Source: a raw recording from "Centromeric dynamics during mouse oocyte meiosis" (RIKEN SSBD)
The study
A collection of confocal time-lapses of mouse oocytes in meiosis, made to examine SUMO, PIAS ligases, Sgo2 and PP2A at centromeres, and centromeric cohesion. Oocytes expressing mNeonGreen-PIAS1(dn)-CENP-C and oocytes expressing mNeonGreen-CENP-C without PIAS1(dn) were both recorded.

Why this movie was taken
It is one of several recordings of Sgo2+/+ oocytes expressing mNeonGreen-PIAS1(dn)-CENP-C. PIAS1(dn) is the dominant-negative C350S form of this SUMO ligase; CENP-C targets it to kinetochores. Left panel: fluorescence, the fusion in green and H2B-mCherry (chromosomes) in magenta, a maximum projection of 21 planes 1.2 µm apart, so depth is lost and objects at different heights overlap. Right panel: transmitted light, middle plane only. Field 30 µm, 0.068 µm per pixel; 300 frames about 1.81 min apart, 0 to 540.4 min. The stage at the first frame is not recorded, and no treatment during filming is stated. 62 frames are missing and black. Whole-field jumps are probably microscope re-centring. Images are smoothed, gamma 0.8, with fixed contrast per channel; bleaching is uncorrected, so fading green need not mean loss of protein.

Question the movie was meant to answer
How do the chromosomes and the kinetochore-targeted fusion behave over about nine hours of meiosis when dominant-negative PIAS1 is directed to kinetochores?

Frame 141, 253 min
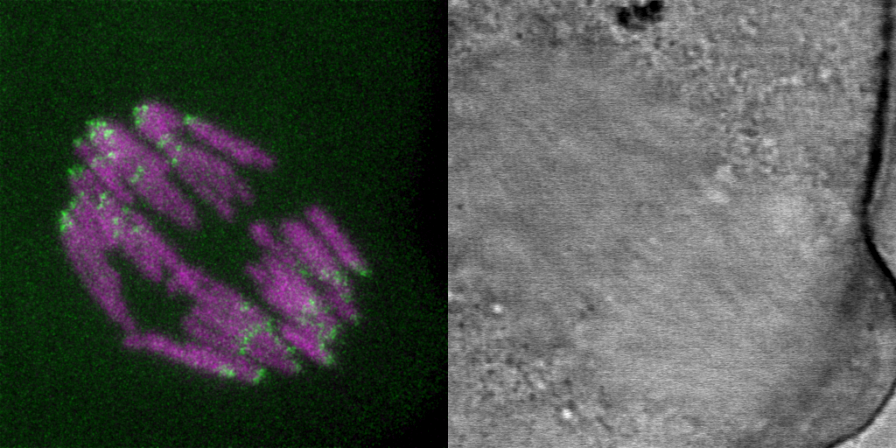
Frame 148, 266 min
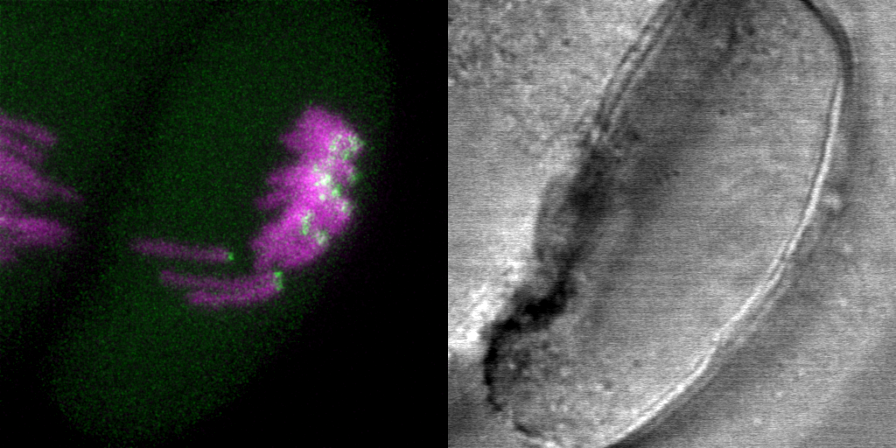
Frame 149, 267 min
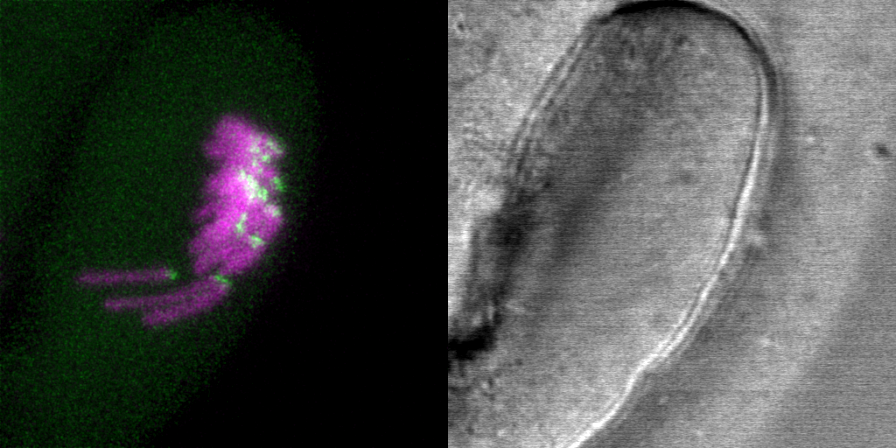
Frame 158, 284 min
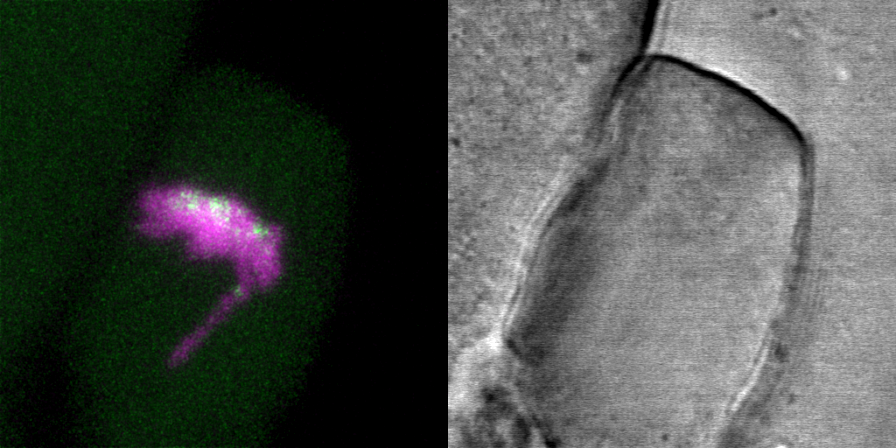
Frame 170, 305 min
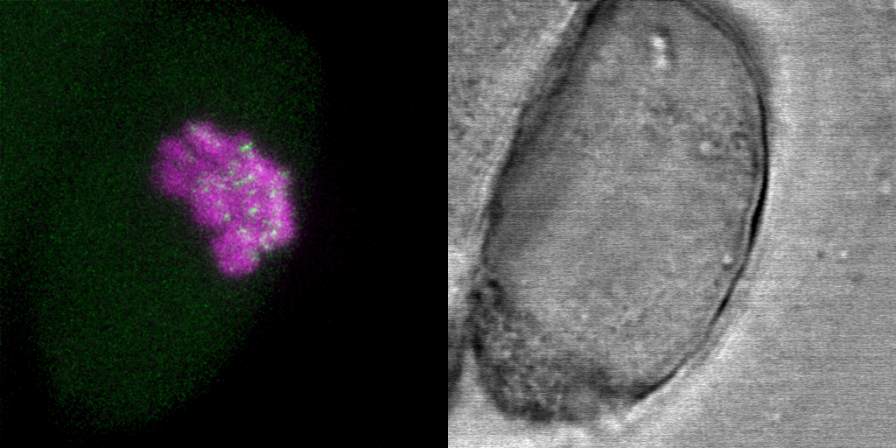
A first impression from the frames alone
A single thin arm with one focus lags beside a two-armed chromosome: possible lone chromatid. Frames: at 266-267 min two trailing arms converge on adjacent fusion foci, as in one dyad. Beside them a third arm of similar single-arm width ends in one small focus. It stays single while the set swings, lags longest and is gathered in by about 291-295 min. Inference: the internal comparison fits a chromatid whose sister cohesion was lost in meiosis I, the error expected if centromeric protection failed. A dyad seen edge-on remains possible, and in a maximum projection brightness would not reveal the hidden arm.

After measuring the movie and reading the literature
Lagging thin chromosome arm, probably a lone chromatid
In one of three mouse egg cells filmed through the first division with a SUMO enzyme disabled at kinetochores, one thin chromosome arm with what looks like one kinetochore dot lags into the polar body; it is probably a chromatid that lost its partner, but a partner hidden in depth is not excluded.

The decisive test, looking for a second arm and focus in the unprojected stacks, could not be run. What follows is indirect.

In meiosis I homologues part while sisters stay joined at the centromere, so each mouse chromosome entering the polar body should have two arms and two kinetochores. Here, in 12 of 12 readable frames from 146 to 158, one thin arm about 6 µm long trails behind the polar-body set with what appears to be one focus at its leading end; it is absorbed by frame 164. It is one object, in one of three movies that show anaphase I.

Could the maximum projection have made it? Yes, if a sister lay well above or below. But stacking is not free: at the adjacent dyad's own focus spacing (about 0.78 µm), two stacked copies should look 1.6-1.9 times as bright as one (a model with assumed axial blur). The lone focus instead has a median 0.54 of the dyad's signal, at or below 0.63 in 5 of 7 shared frames. When the dyad's two foci merge in projection they reach about twice the lone value.

Several results weaken this. Two of the seven ratios are 0.74 and 0.78. With light smoothing, frames 151 and 154 show a second weak peak, and in 154 the arm is also widest and brightest, as a glimpsed sister might be, though the focus is not brighter overall. The known dyad itself appears as one peak in 4 of 7 frames, so peak counts say little. The dyad's arm values scatter too widely to make the H2B comparison strong. A rotation control on the off-plate chromosome was too noisy. I put a true lone chromatid at about 60% and an edge-on dyad at about 35%.

Cause and timing are untested. Failed protection, cohesion lost after anaphase onset, and predivision of a univalent (PMC4507009) would look alike. A strand toward the egg-side set at frame 144 suggests that late disengagement contributes to the lag. No sister was located. L8 and L5 gave no clear equivalent, and no control anaphase exists in the movies opened, so PIAS1(dn) cannot be blamed from these data.

The probable source, Ding et al. 2018, could not be read; a later paper credits it with showing that SUMO and PIAS maintain pericentromeric cohesion after anaphase I. The nearest paper opened, PMC5612927, reports single sisters in and after anaphase I when Sgo2 is mislocalised. What remains new is at most one live example of an expected kind of error.

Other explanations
(1) Dyad seen edge-on, second arm and focus hidden in depth: about 35%. For: stacks missing; possible second peak at frames 151 and 154; the neighbour's foci may be about 1.3 µm apart at frame 144 (by eye); rotation about the arm's own axis is invisible. Against: hiding needs wide z separation along the arm for 22 min, otherwise extra brightness is expected. An empirical check was inconclusive: the off-plate chromosome showed one peak in 9 of 85 frames, longest run 2, but the detector also counted noise (3-11 peaks in many frames) and this is a different kind of object. Its total green fell only 16% from two-peak to one-peak frames.
(2) Single chromatid from equational segregation of a univalent, a sub-route of the main explanation that cannot be separated from cohesion loss. For: PMC4507009; an off-plate chromosome with foci at one end. Against: it was not shown to be a univalent, and no egg-side sister was found.
(3) Late disengagement of an ordinary long arm: may explain the lag (strand at frame 144), not the single dim focus.
(4) Fragment or noise: under 5%; full-length arm with a focus in 12 frames.
(5) Non-specific effect of CENP-C fusion, injection or imaging: untestable, no control anaphase.

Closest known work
Nearest opened: PMC5612927 (passages). Mps1 inhibition mislocalises Sgo2; single sisters in 82% of oocytes after meiosis I, sometimes visible in fixed anaphase I. Same object; different cause, fixed cells, many oocytes. 
PMC4507009 (opened, passages): live 3D tracking in aged mouse oocytes; univalents lead to sister predivision in MI. Same object by the rival route, with better tracking.
PMC12436617 (opened, passages): single sisters after MI when separase is not inhibited; cites the SUMO work. Different manipulation.
PMC13192740 (opened, passages): anaphase I lagging in 92.2% of juvenile and 15.1% of young-adult oocytes; lagging alone is no evidence of cohesion loss.
Ding et al. 2018 (NOT opened): same probable data.
Left as new: at most one live example, in a PIAS1(dn)-CENP-C oocyte, of a probable lone chromatid lagging and then being captured by the polar-body set.

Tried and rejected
Thresholded area and spread over time to find anaphase. Intact chromosomes in frames 141-144 as dyad controls: overlap made fits unreliable. Joint fits of both dyad arms mostly hit the width bound. Off-plate chromosome as a rotation control: detector too noisy to use. Lone-arm cross-profiles, frames 152-156: no consistent split; one weak dip in one segment at 156. Later polar body, frames 172-227: too crowded to count. L8's small body (about 3 µm2): a broad or double focus by eye, so probably a small dyad, not measured. L5 scattered bodies from about frame 88: possibly the paper's phenotype, not counted; focus number of L5 lagging rods not measured.

